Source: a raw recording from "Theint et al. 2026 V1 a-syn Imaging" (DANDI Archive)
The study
The authors inject primary visual cortex (V1) of Thy1-jRGECO1a mice with alpha-synuclein pre-formed fibrils, which seed aggregates like those of Lewy body dementias, or with a control solution, and image the awake mice through a cranial window over the following months.

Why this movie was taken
It is one of many recordings of spontaneous and visually evoked activity; nobody chose it for what it shows, and it may be uneventful. The awake, head-fixed mouse faces a black screen, 2 months after injection; the file does not say which injection it got. Two-photon imaging, upper layers of V1. jRGECO1a is a red calcium indicator that brightens in neurons and their processes when they fire; it does not report aggregates. Left: fluorescence. Right: rise above each pixel's 30th percentile in this clip, black 0% to white +90%; faint flickering grain is photon noise. Pixels 1.1 µm, each panel about 0.41 mm wide. 150 frames, 0.4 s apart (4 raw frames averaged, so brief events are blurred), 0 to 59.6 s, cut from a longer recording. Sideways motion was aligned; motion in depth remains. Bleaching is uncorrected.

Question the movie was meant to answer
Which neurons and processes are active without a visual stimulus, when, how often, and are they active together or separately?

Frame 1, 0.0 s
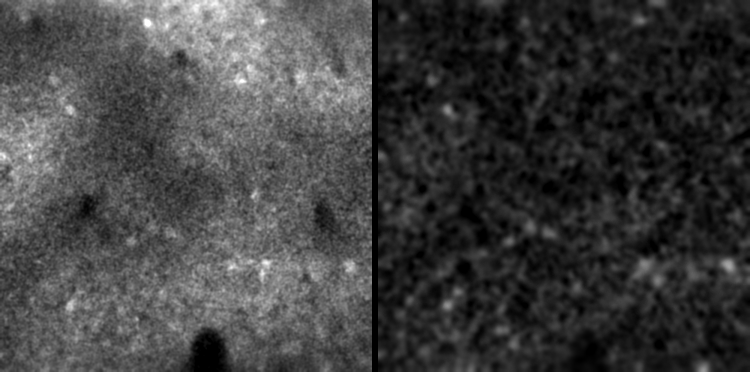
Pyramidal neurons of upper visual cortex are the source of this signal: the Thy1 promoter drives jRGECO1a mainly in glutamatergic pyramidal cells (PMC6181368). When such a cell spikes, voltage-gated channels admit calcium, and the sensor binds it and brightens. It fades quickly: in anaesthetised mice of such Thy1 lines, the half-decay after a visual response was about 0.11-0.18 s (PMC6181368), shorter than one frame here. Dendrites can also brighten through synaptic input or local spikes. The tissue here is mostly neuropil, a dense felt of dendrites and axons too fine to separate, which gives the diffuse glow. Unlabelled blood vessels probably form the sharp dark gaps, and the broader dim areas are probably shadows of vessels above. The compact bright points, several micrometres to about 10 µm wide, could be small or partly focused cell bodies or dendrites cut across; one frame cannot tell.

With only a black screen, activity must come from recurrent cortical, thalamic and arousal-related drive. In other work, alpha-synuclein aggregates alter cortical circuit function and synapses, but this animal's injection is unknown.

At this moment the neuropil is modestly raised across the whole field, on average about 11% above baseline, while few single sources stand out: a short row of three, a pair nearby and a few at the far side. One frame cannot separate firing from a small depth shift or early, unbleached brightness.

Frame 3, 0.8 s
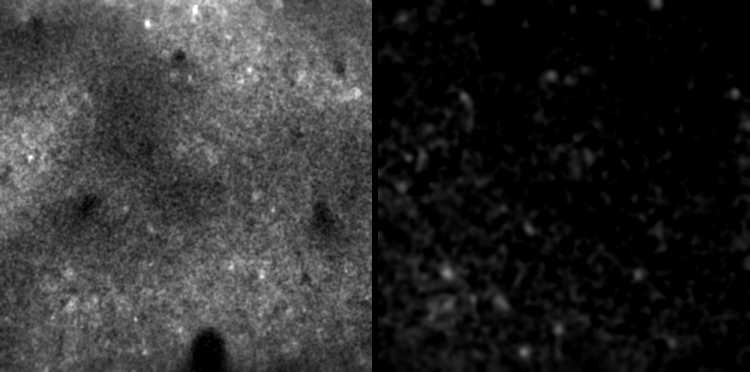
Individual processes brighten briefly and separately, with no sign of a shared burst. At 0.4 s a point near the far margin brightens abruptly, with a short, faint process trailing from it, and by 0.8 s it has largely faded. One of the compact points in the lower left peaks at the same time, then dims as a neighbour about 40 µm away stands out instead. The processes raised at the start have mostly faded. Rising within one frame and falling within the next suits a single spike or short burst clearing from jRGECO1a, or a local dendritic event.

The diffuse neuropil signal also drops, most clearly in the upper and far parts of the field and less in the lower left. Reduced population input could do this, but small vessel gaps look different at the same time, so a slight depth shift probably contributes. That also weakens any firm claim that the single-frame points were all true calcium transients.

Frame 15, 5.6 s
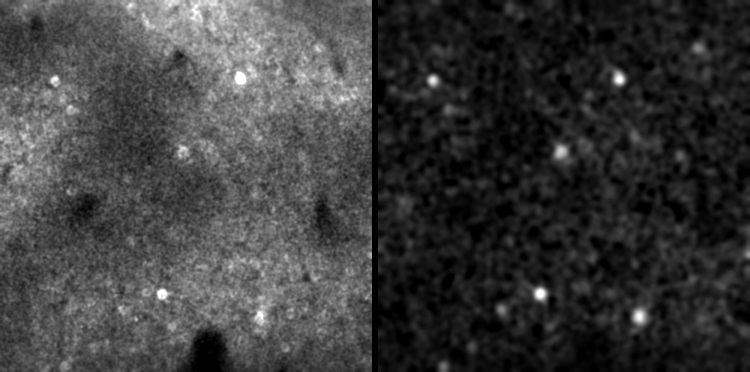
A small, scattered set of neurons moves from near silence to strong activity within about 1.6 s. After the field-wide low at 3.2 s, one compact source at upper left brightens strongly, peaking at 4.8 s, along with a weaker one that is gone by 5.6 s. By 5.6 s the first is still bright and four others, roughly 100-350 µm apart, have joined it. Their large rises probably reflect short spike bursts. The surrounding neuropil also rises, by about a sixth from its low, so a shared recurrent or arousal-related drive may be recruiting them, though one overlap cannot separate that from chance.

Several sources are round, about 10-13 µm wide, and some faint neighbours look ring-shaped, as cytoplasmic sensor around a dark nucleus would, so these are more likely small cell bodies than cut dendrites. Resting structures keep the same appearance from 3.2 to 5.6 s, so the focal plane held steady and both the low and the rise are probably neural.

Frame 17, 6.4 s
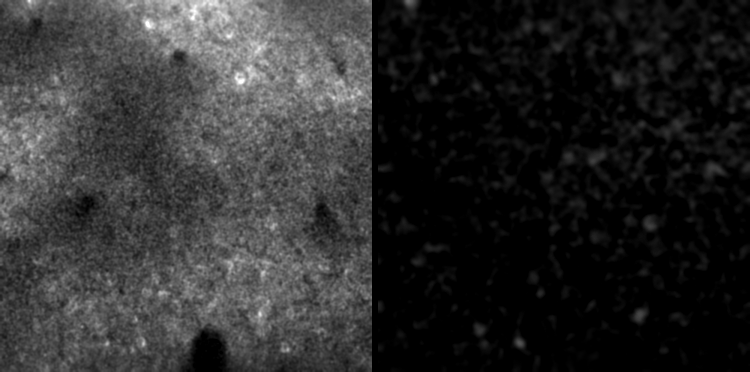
The active neurons fall quiet one by one, not in unison. By 6.0 s the upper-left cell that led the group has dropped to about half and the upper-right one further, and the central cell is fading. One lower cell is still strong, and the lower-right cell keeps rising, with a faint extension, possibly a dendrite, on one side. This staggered order suggests overlapping but separately timed spike bursts, with calcium then being pumped out and released from the sensor.

By 6.4 s almost every source is dim and the neuropil has dropped too. The lower-right cell falls from its peak to about a quarter within one frame. That is no faster than jRGECO1a allows, given half-decays of 0.11-0.18 s in other Thy1 mice (PMC6181368), so it simply stopped firing. The focal plane looks unchanged, so this quiet is probably real.

The upper-right source now appears as a ring with a dark centre, supporting a cell body whose nucleus largely excludes the sensor.

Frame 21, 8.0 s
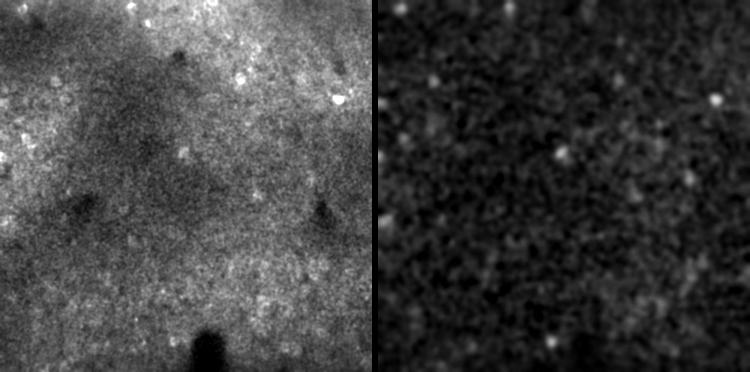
The ring-shaped upper-right neuron fires again soon after its last fade, this time while the network around it is quiet. It brightens strongly at 6.8 s, is much dimmer at 7.2 s and is near baseline by 7.6 s, with its dark-centred ring visible again. That course fits a short spike burst clearing from jRGECO1a. An upper-left cell rises more weakly alongside it and persists at 7.2 s. The neuropil is only at its usual level at 6.8 s, so this firing needs no large, field-wide drive.

At 7.2 s a process about 30 µm long, probably a dendrite, brightens most at one end; its length fades by 7.6 s while that end stays faintly raised. A back-propagating spike or local dendritic event could explain it.

By 8.0 s a different scattered set is active, including a bright far-right cell, a central one and one near the large vessel, with raised neuropil. The central cell was also part of the group at 5.6 s. The focal plane is unchanged, so these are probably real calcium rises, and weak shared drive is possible.

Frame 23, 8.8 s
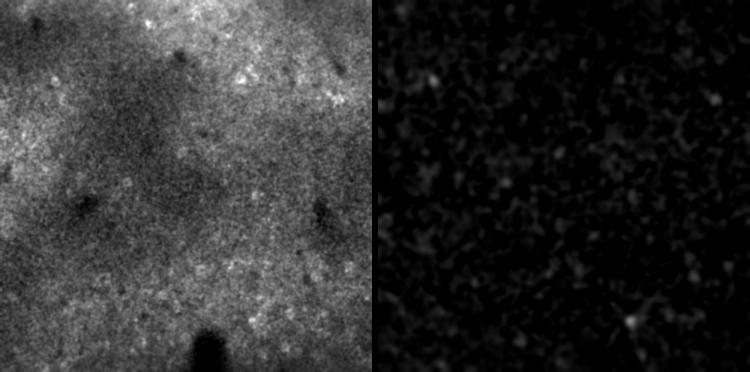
The scattered group active at 8.0 s goes quiet, again at different rates. The far-right neuron fades in steps, still bright at 8.4 s and only a trace by 8.8 s, so it probably fired a few more spikes as the burst ended, because the sensor alone would clear within a frame. The central source and the one beside the large vessel are already almost gone at 8.4 s, as expected if they stopped at once. The weaker upper-left cell persists throughout, so its firing lasts longer.

A different source left of centre appears only at 8.4 s. At 8.8 s one lower cell brightens with a faint extension, possibly a dendrite, while the neuropil falls to near baseline. Its signal therefore does not depend on a field-wide rise. Dark-centred rings are easier to see in that frame mainly because the glow around them has dropped; the plane itself appears steady, so the quiet is probably real.

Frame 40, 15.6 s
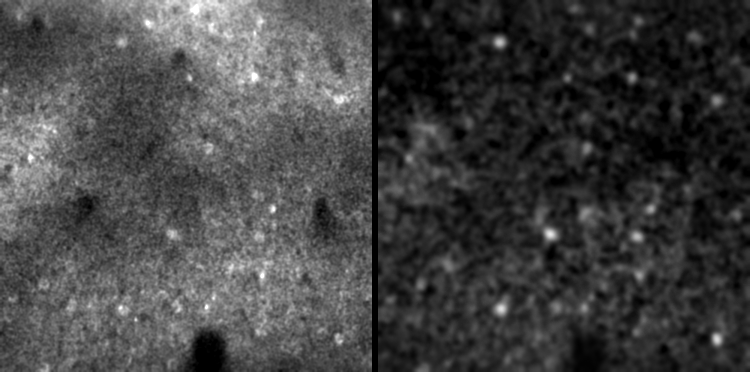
Firing passes through a changing set of neurons, with only partial overlap from moment to moment. At 10.0 s the central cell brightens strongly over quiet neuropil, with weaker rises in the ringed upper-right cell and a neighbour. By 11.2 s it is dim, while the upper-left cell, a far-right cell and two touching sources in the lower left are active. The ringed cell peaks again at 12.0 s, so it, the upper-left and the central cell are all repeat firers. At 13.2 s the strongest source is a right-hand cell that fades stepwise by 14.4 s. A left-of-centre cell is bright with it and gone by 14.4 s, when the lower-left cell that flashed at 0.4 s dominates.

By 15.6 s many mostly new sources overlap, and the neuropil rises in the left and lower field. Shared cortical or arousal-related input could recruit sparse cells in this way. However, the tissue has been moving in depth since about 12.4 s: the familiar upper rings have given way to compact points. Part of the turnover after that time, and perhaps of the broad rise, is therefore a change of which cells are in view.

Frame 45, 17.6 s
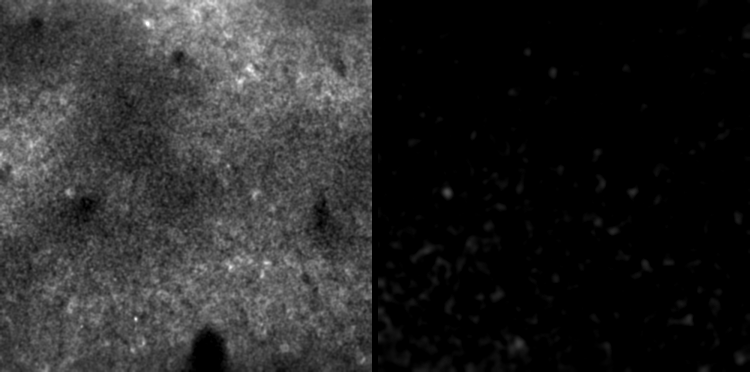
The broad activity that began around 15.6 s continues until about 17.2 s while individual neurons take turns within it, then the whole field falls quiet. A cell just below the centre, new at 15.6 s, stays bright through 16.4 s and fades by 17.2 s, which needs repeated spiking because the sensor clears faster than that. As it wanes, a lower-left source about 13 µm from the one active at 15.6 s rises at 16.4 s, peaks strongly at 16.8 s and halves by 17.2 s, as a short spike burst would. An elongated patch near the left margin, probably dendrites or several processes together, outlasts many single sources. Staggered firing over raised neuropil fits shared drive with separate spike timing, though the shifted focal plane also contributes to which cells are seen.

By 17.6 s the neuropil drops almost everywhere within one frame, by about 15%, and only a cell near the left vessel remains faintly raised. The tissue had already settled nearly back to its usual plane at 17.2 s, and this level is below what that plane showed before. The fall is also slow enough for jRGECO1a, so loss of shared input is the likelier cause.

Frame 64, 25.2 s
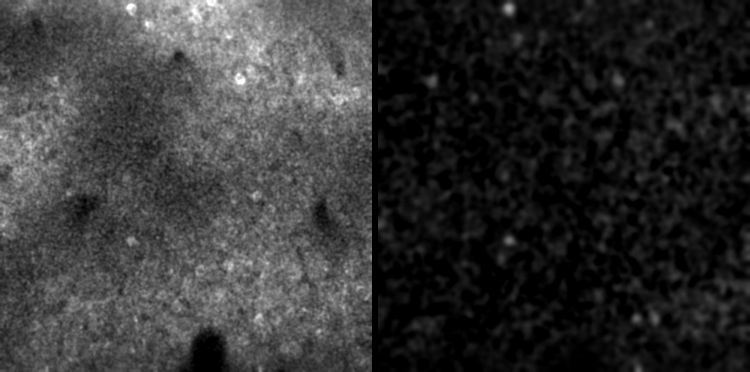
The network comes back from a deep quiet, its lowest neuropil so far at 18.0-18.4 s, as a few cells firing in sequence rather than a broad burst. At 18.8 s a neuron beside the large lower vessel is bright and a central one rises more weakly, over low neuropil. The vessel cell is back at baseline at 19.2-19.6 s and fires again at 20.0-20.4 s, so these are two separate bursts; the central cell rises again with it and an upper-left neighbour joins. All are gone by 21.6 s, when another cell about 30 µm from that neighbour is active instead, so nearby neurons need not fire together, and a lower-right cell is strongly active.

The upper-left repeat firer returns at 22.4 and 23.6 s. A left-of-centre cell is active at 22.8 s, almost dark at 24.0 s and active again at 24.4-25.2 s. The lower-right cell also returns weakly, paired with a neighbour about 20 µm away.

The neuropil returns to its usual level without a clear burst. At 25.2 s the upper-right ring brightens against its surroundings while the plane stays the same, so it has probably started to fire.

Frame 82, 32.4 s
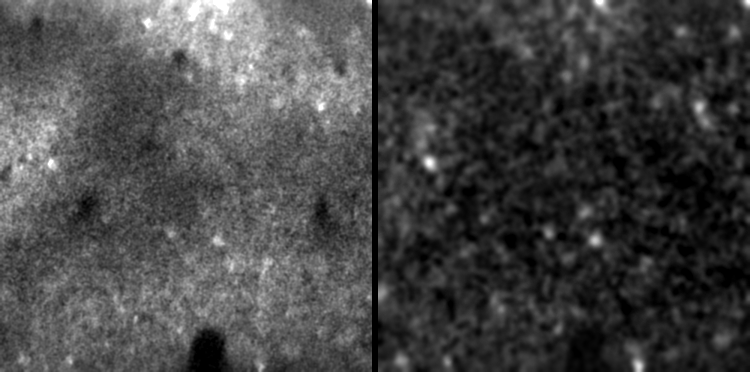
The network alternates between isolated firing and near silence, then enters another broad rise. The upper-right ring, rising at 25.2 s, peaks at 25.6 s and is dim by 26.0 s, a clear burst. The upper-left neuron is strongly active at 26.4-26.8 s, weak by 27.6 s and slightly raised again at 31.2 s, so it remains a repeat firer. At 28.8 s a far-right cell and one nearer the centre, about 100 µm apart, are bright together; both are gone by 30.0 s, when almost nothing exceeds baseline. At 30.8 s a lower right-hand cell and one at the far margin fire strongly as the neuropil lifts briefly.

By 32.4 s the neuropil is raised across most of the field. The strongest source within the field, at left, lies beside a diffuse elongated patch, probably dendrites; another at right is drawn out like a cell or process with a short dendrite. The rings have again given way to compact points, and several sources sit exactly where cells were lit at 15.6-17.2 s. The tissue has therefore probably moved to the same depth as then. Body movement could both displace the brain and accompany arousal-driven firing, so this rise cannot be read as purely neural.

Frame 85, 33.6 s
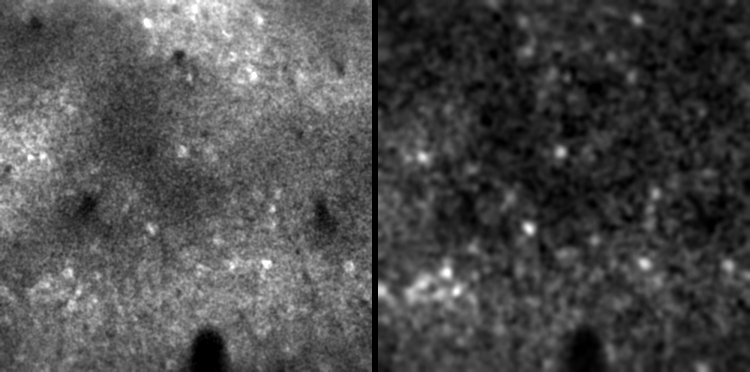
Activity passes from scattered single neurons to a tight local group in the lower left, within a broad rise that dips and then climbs to its highest level so far. The neuropil eases at 32.8 s but is high again at 33.2 s and peaks at 33.6 s. The left source stays bright and shows a thin extension, probably a dendrite, before fading by 33.2 s, while an upper cell and one near the large lower vessel have come on. A cell just below the centre is bright by 32.4 s, strongest at 32.8-33.2 s and down to a trace at 33.6 s. That course needs repeated spiking, because jRGECO1a clears within a frame.

By 33.6 s several touching sources within about 60 µm in the lower left brighten together, with diffuse signal between them and raised neuropil around. Shared local input to neighbouring cells, or one neuron's branching dendrites, could explain this. A new left-of-centre source also appears, and the usual central cell fires. Many sources at 32.8-33.2 s repeat the set seen at 16.4-16.8 s, and the plane is only now moving back. The cluster's abrupt onset may therefore be partly optical.

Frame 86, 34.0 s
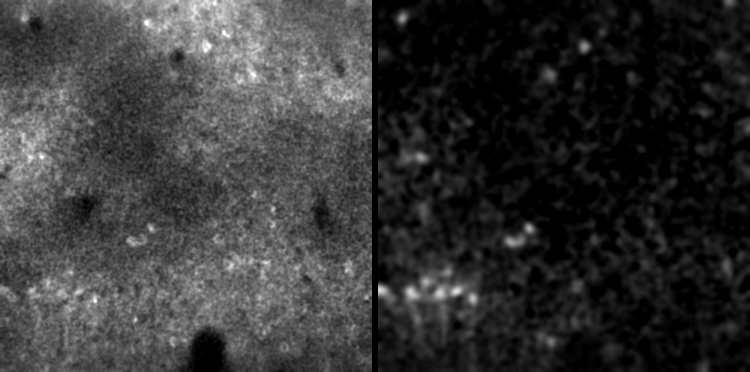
The lower-left group is the main signal that persists as the rest of the field drops, but its changed form weakens a reading of pure local co-firing. It now lies as a row of points about 100 µm long, with parallel faint streaks below several of them. Dendrites could look like this, but tissue movement during the scan explains the shared direction better, so some points may be displaced or repeated views of the same structures. At least two points keep their places from 33.6 s, so they are probably real.

The left-of-centre source dims but stays visible. Just beside it, a curved source about 20 µm across appears. It lies where the left-of-centre cell fired at 13.2 and 22.8 s, so it is probably the cytoplasmic rim of that cell body. Two upper sources also come on. The central cell and a lower-right cell fade within one frame, which jRGECO1a clearance can explain. Dark-centred rings become clearer in the lower field as the tissue settles back toward its usual depth, so part of the turnover is still optical.

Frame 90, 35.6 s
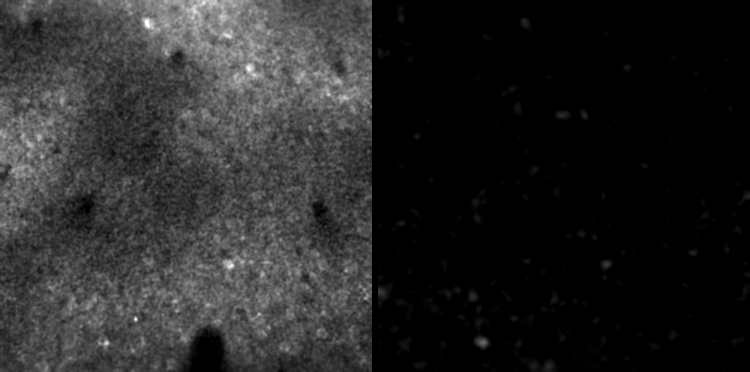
The lower-left group dims over two frames, and the network then moves toward quiet, interrupted by one isolated neuron. At 34.4 s several points of the row are still in the same places, but the streaks below them are gone. Those points are therefore probably real neighbouring cells or processes, which restores some weight to local co-activation over the repeated views I suggested at 34.0 s. The left-of-centre pair fades alongside them, leaving at most a trace by 34.8 s.

At 34.8 s a compact source nearer the lower edge brightens sharply over low neuropil, then declines stepwise through 35.2 and 35.6 s. That fast rise and a fall slower than the sensor's own clearance fits a burst followed by a few more spikes, with no need for a field-wide drive.

By 35.6 s the neuropil is close to its lowest level. The tissue is back in its usual plane from 34.8 s onward, so reduced input, rather than depth, probably explains this quiet. Several upper cells look bright yet barely exceed their own baseline, so brightness alone does not show firing.

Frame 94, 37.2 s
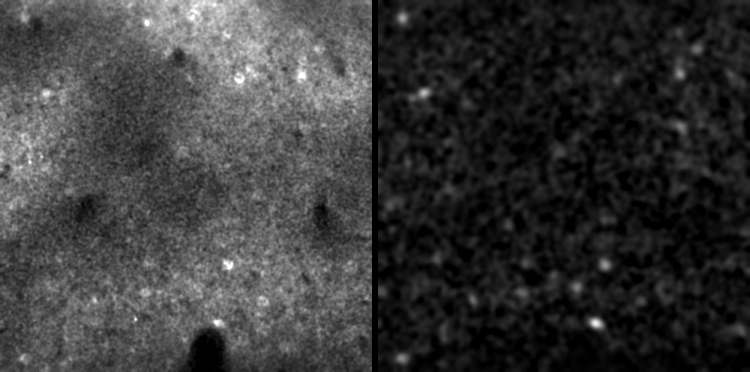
The network leaves its quiet spell through a few widely spaced neurons firing in a staggered order, over a modest rise in neuropil. Almost nothing exceeds baseline at 36.0 s. By 36.4 s the neuropil lifts weakly over much of the field, and a cell in the upper-left corner begins a rise that lasts through 37.2 s. At 36.8 s a lower cell right of centre jumps to the strongest signal here, then falls to about half by 37.2 s, as the end of a spike burst would. It was already visible at 35.6 s, so entering the plane is an unlikely explanation. A left cell peaks with it, while a cell about 65 µm from the strongest one, beside the large vessel, peaks one frame later as far-right cells appear.

Weak shared drive with separate spike timing would fit. Resting structures look the same from 36.0 to 37.2 s, so both the silence and the recovery are probably neural. The upper-right ring brightens modestly against its surroundings at 36.8 and 37.2 s, which with a steady plane suggests weak firing.

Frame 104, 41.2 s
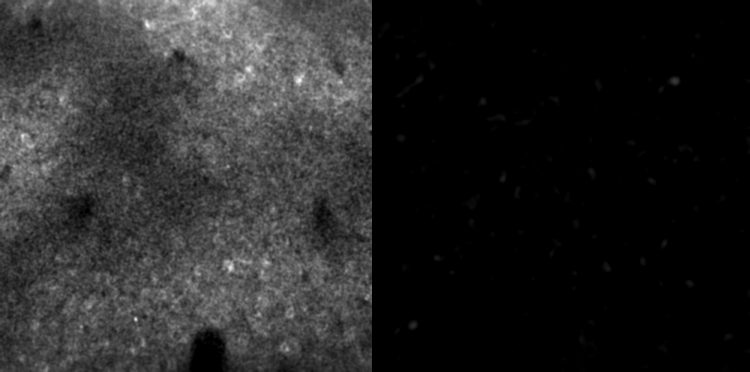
The network makes a brief rise, then smaller ones, and reaches one of its quietest points. The neuron beside the large lower vessel, dominant at 37.2 s, is indistinguishable from baseline by 38.0 s, while the lower-left corner cell stays bright, so they decay separately. The neuropil lifts across the field at 37.6 s, when a central, a left, a right-hand and several other cells are active together, and stays high at 38.0 s as the central cell already fades; by 38.4 s most of this has gone.

The neuropil lifts again at 38.8 s. After a lull at 39.2 s, left, upper-right and lower-right sources come on at 40.0 s over low neuropil. At 40.4 s the same central cell is active again with the neuropil only at its usual level. It also fired over quiet neuropil at 10.0 and 18.8 s, so a field-wide rise is not required to recruit it.

By 41.2 s only the upper-right source and a faint process about 30 µm long, probably a dendrite, stay slightly above baseline. The focal plane is steady throughout, so this quiet probably reflects reduced input rather than focus.

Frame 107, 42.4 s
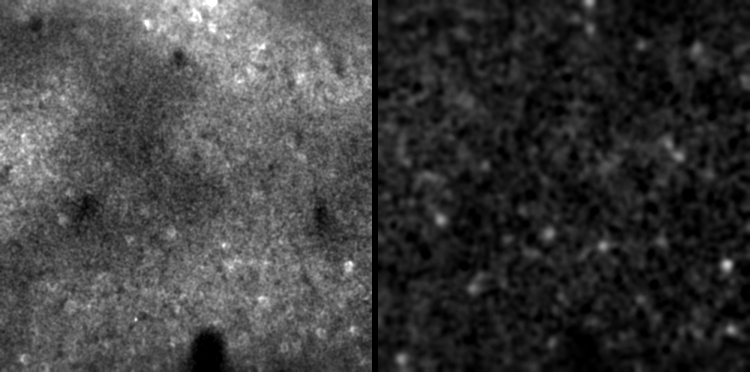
The network comes out of its quiet in a graded way: the neuropil rises at each step from near baseline to a broad, modest elevation at 42.4 s, and individual neurons join at different times. At 41.6 s there is mainly weak, patchy neuropil signal and the upper-right source that outlasted the last lull. By 42.0 s an upper cell, a lower left-of-centre cell and a far-right cell are active, with the repeat-firing cell beside the large vessel. The first two are gone by 42.4 s, while the far-right cell strengthens, as repeated spiking would produce. A cell near the left vessel, faint at 42.0 s, is now clear, and another source left of centre and a close pair on the right also appear.

A climb over about 1.2 s with staggered cells fits growing recurrent or arousal-related input better than one synchronous burst. Losses within a single frame are what jRGECO1a's fast clearance predicts, and the plane changes little if at all, so focus probably plays only a minor part.

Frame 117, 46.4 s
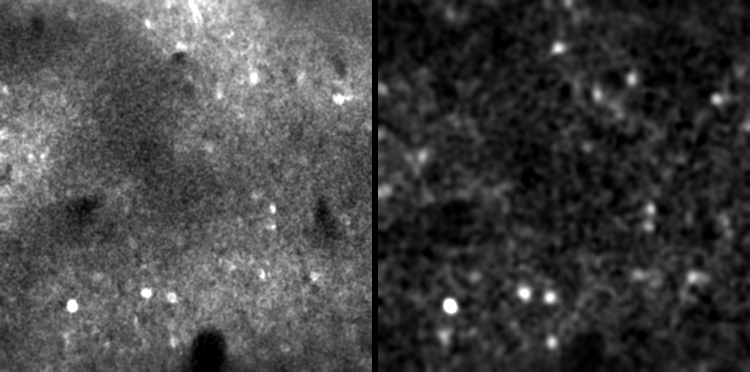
The network falls to sparse activity and then builds stepwise into the state with the most cells bright at once so far. The activity of 42.4 s decays by 43.2 s, leaving weak traces, and almost no cell exceeds baseline at 43.6 s. The upper-left repeat firer is active at 44.4 s over quiet neuropil, weaker at 45.2 s and gone by 45.6 s, a short burst.

A source beside the small upper vessel is weak at 45.2 s, bright at 45.6 s and still active at 46.4 s; one lower-left source and one of a far-right pair also persist. By 46.4 s new sources have joined them, including the strongest, about 80 µm from a bright lower-left pair, and the neuropil is high, most clearly at left and above. Growing shared input with staggered recruitment would explain this. However, the tissue shifts in depth from about 45.6 s, and lower rings give way to compact points. The strongest cell and several others were last bright at 13-15 s, when the plane was displaced in a similar way. A change of which cells are in view therefore probably accounts for part of this crowding.

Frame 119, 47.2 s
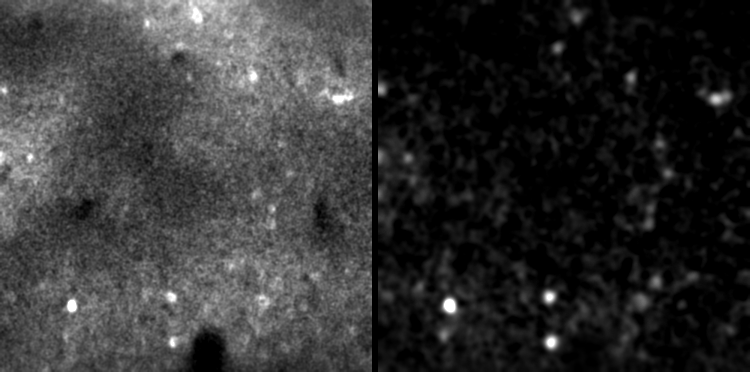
The broad co-active state collapses, but a few lower-left neurons keep firing. The neuropil falls at 46.8 s and is back at its usual level by 47.2 s, yet the strongest cell does not dim, and one about 50 µm below the lower-left pair climbs to a peak at 46.8 s and stays there. The sensor clears within a frame, so repeated spiking is the likelier explanation, without continued field-wide drive. Within the pair, under 30 µm apart, one cell fades within 0.8 s while its partner stays bright, so neighbours again end separately. The plane stays displaced through these frames, so the neuropil fall is probably neural, but the strongest cell's persistence does not show whether it was firing before it came into view.

The far-right source strengthens, then spreads to about 35 µm, probably two adjoining cells or a cell with a dendrite. Nearer the centre, the right-hand pair fades into a faint, beaded row almost 100 µm long, possibly one dendrite.

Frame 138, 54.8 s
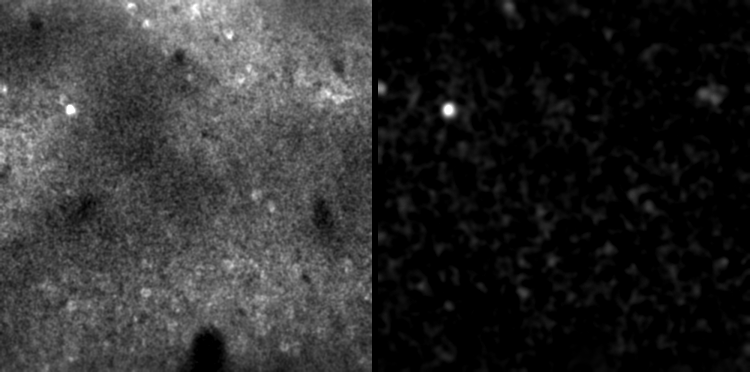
The lower-left neuron remains the most persistently active cell of this stretch while the network around it thins to near silence. Still strong at 48.4 s, it drops to about half at 49.6 s, returns to full brightness at 50.8-51.6 s, stays raised through 53.6 s and nears baseline at 54.8 s. The plane is steady from about 49 to 52 s, so the dip and recovery reflect its firing: a prolonged discharge with a pause, since the sensor clears within a frame. The tissue drifts back toward its earlier depth by 54.4-54.8 s, so the final fall may be partly optical.

The far-right source, about 370 µm away, dips and peaks with it, but is gone by 53.6 s. Shared drive is possible, yet the neuropil barely rises and the two end separately, so chance is also plausible. The other lower-left sources drop out, one by 48.4 s, the next mostly by 49.6 s, and a cell at the left margin peaks on its own at 53.6-54.0 s.

At 54.4 s one of the earlier lower-left pair fires almost alone. At 54.8 s an upper-left neuron, about 35 µm from the repeat firer and last clearly active at 21.6 s, is strongly active over low neuropil, so intense firing here needs no visible population rise.

